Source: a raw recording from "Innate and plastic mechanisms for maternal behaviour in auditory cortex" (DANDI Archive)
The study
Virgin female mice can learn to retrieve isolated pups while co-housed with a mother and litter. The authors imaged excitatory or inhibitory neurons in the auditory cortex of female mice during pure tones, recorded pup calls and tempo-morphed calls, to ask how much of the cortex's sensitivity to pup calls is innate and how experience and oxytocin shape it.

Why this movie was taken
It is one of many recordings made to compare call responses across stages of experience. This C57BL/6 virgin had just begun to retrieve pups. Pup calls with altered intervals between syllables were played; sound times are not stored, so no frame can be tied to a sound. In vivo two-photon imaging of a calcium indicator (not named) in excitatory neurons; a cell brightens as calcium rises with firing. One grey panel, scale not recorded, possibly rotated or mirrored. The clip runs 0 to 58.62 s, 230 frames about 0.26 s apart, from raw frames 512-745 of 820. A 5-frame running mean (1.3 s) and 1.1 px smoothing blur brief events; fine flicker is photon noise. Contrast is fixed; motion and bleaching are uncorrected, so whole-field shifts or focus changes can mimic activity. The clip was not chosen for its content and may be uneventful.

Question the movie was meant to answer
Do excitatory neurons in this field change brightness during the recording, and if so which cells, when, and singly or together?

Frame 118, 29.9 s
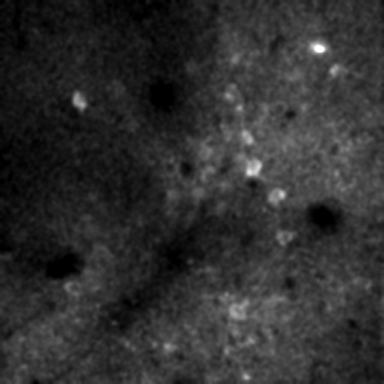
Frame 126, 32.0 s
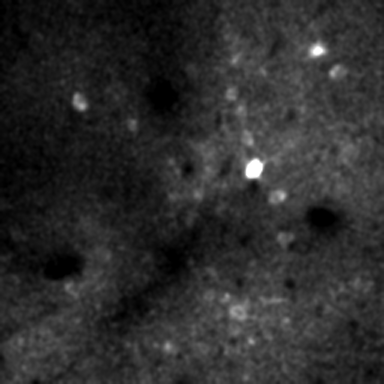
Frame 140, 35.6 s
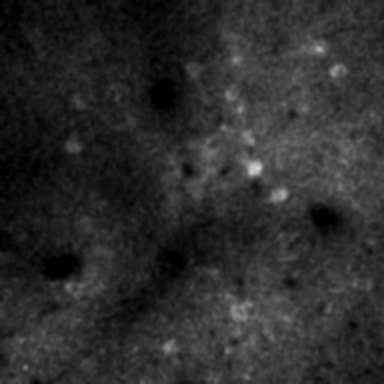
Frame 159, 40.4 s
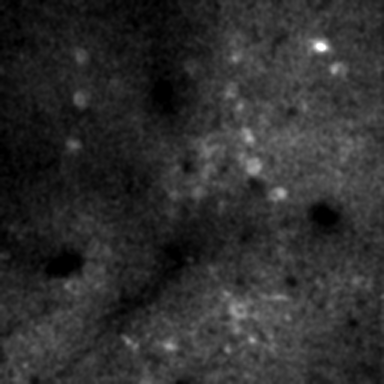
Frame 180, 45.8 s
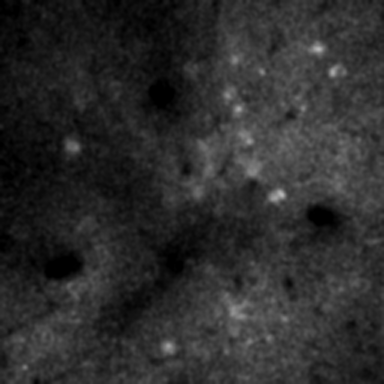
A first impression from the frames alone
Overlapping episodes recur about 10 s apart, with the lower horizontal process as a common marker. Seen: overlapping somatic rises start near 30, 40 and 48-50 s. The upper right neuron and the horizontal process beside the lower ring-shaped cell brighten in all three. A faint line also seems to leave that ring-shaped cell in the 10.0 s panel, close to the spindle cell's transient, although an earlier note judged the process dim near 9.5 s. Inference: a recurring input (sound spacing, slow network state or arousal) could pace a subset of cells and one reliable dendrite or axon. There are few cycles, other cells fire between them, and small tissue movements accompany the episodes, so the rhythm is tentative and the recurrence is firmer.

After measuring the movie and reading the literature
Three group brightenings; rhythm is unproven
In one recording of a mouse's hearing cortex, cells and a thin nerve fibre brightened together three times about ten seconds apart, but tests do not establish a regular rhythm, a repeating group of cells, or a cause.

The tests that came out against the claim come first. A ten-second rhythm is not established: 40 frames is the strongest period, but once the search over periods is allowed for, P = 0.28, and the mostly somatic upper field does not show it. None of five other recordings shows it reliably. The test that matters most, alignment to sound or behaviour, cannot be run here.

What is seen is narrower and real. In this one clip, excitatory cells and neurites brighten together three times, at 30.2, 40.7 and 49.9 s, involving 28%, 21% and 33% of 58 detected structures. Windows placed between contain few responders. Extra time averaging leaves the same three bursts, so the running mean did not create them, although it blurs their onsets. The clip is a part of a longer recording, so their spacing may be a chance excerpt.

The episodes are not one group replayed. The central cell is strong in the first and third and weak in the second. The second recruits only 2 of 34 upper-field structures. The third has two steps, near 47.5-48 s and near 50 s. Six of 58 structures join all three, more than the 1.4 expected, but five of them are neurite pieces or puncta. Keeping one of those five leaves 2 of 54, no longer distinguishable from chance at that threshold (P = 0.16), although a looser threshold gives 7 of 54, P = 0.008.

The first reader's marker holds: the horizontal process and the upper right cell rise in 3 of 3. The process is two pieces that rise together, and the ring-shaped cell beside it does not follow, so it probably belongs to another neuron, which is an inference. It is near baseline at 10 s. Movement accompanies the episodes, and motion terms fit 44% of its variance, yet frames with matching displacement stay dark for the first two episodes; only two such frames exist for the third. A vessel also changes contrast at 30.7 s, so a small focus change is not excluded.

The cause is untested. Repeated calls and spontaneous twitch or arousal are about equally likely. Both fit known work: PMC13326863 links spontaneous and tone-triggered twitches to auditory cortex cells, and PMC12685297 reports varying ensembles across repeats. The source paper could not be opened. What is left is one neurite bright in three of three events: an ordinary finding with a modest detail.

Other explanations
1. Spontaneous arousal or twitch, spacing by chance: about 40%, equal to sound. For: image displacement peaks at 9.7, 23.0, 30.2, 40.2 and 52.2 s, so each episode is near one; bursts elsewhere are irregular. Against: displacement at 9.7 and 23.0 s came without a threshold-crossing burst. Behaviour was not recorded: untested.
2. Intrinsic network event or slow oscillation: about 15%. For: shared bursts occur in all movies. Against an oscillation: P = 0.28, absent in 5 of 5.
3. Motion or focus artefact creating the process: about 5%. Against my reading: motion and image quality terms fit 44% of process variance; the vessel at (323,216) is deeper at 30.7 s (-287 against median -236, sd 16), so some focal or neuropil change occurred; only 2 matched frames exist for episode 3. For my reading: frames with matching dy outside episodes (97 and 61) never exceed 45, against 194 and 189 in episodes 1 and 2. Axial displacement cannot be tested in a single plane.
4. Process belongs to the ring cell: unlikely, correlation 0.05, though the stub touching that cell is brightest partly in the same episodes.

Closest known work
Nearest, PMC13326863 (opened, passages): two-photon imaging of excitatory auditory cortex cells; twitches occur spontaneously or after tones and 6.3% of neurons are modulated by spontaneous whisking. Same: movement and a subset of cells change together. Differs: measured behaviour, known tones. Left as new: only the example of one neurite bright in 3 of 3 episodes.
PMC12685297 (opened, passages): repeats of a sound recruit differing ensembles. Same: changing membership. Differs: known sound times.
PMC9905016 (opened, passages): sounds evoke small movements that predict visual cortex activity. Differs in area and method.
PMC13321355 (opened, passages) and PMC8387235 (opened, passages): same field; no match in the passages read.
PMC6664352 (not opened): calcium signals in somata, axons and dendrites, background only.

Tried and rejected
Tests the claims need. Run: period search with the maximum statistic (came out against the rhythm); overlap after reducing neurite ROIs to one, and in upper-field ROIs only, at three thresholds (mostly against a recurring ensemble); other movies (against); matched displacement (against an in-plane artefact for episodes 1-2). Cannot be run: alignment to sound, pupil or locomotion; all 820 raw frames; axial motion; a silent recording.
Rejected: a fixed 20- or 40-frame clock shared by six movies; the independent-shift P for period 40, which is too liberal (below 0.01 in three movies without a rhythm); process as fourth event at 10 s.
Processing: the clip was chosen without regard to content, but is only 234 of 820 raw frames, so three cycles may be a chance excerpt. The 5-frame mean and smoothing blur onsets by about 1 s and lengthen events; they cannot place separate bursts 10 s apart, and further 5- and 9-frame means leave the same three. Clipping hides peak heights in bright somata, not in the process. Single-plane imaging leaves axial shift open.

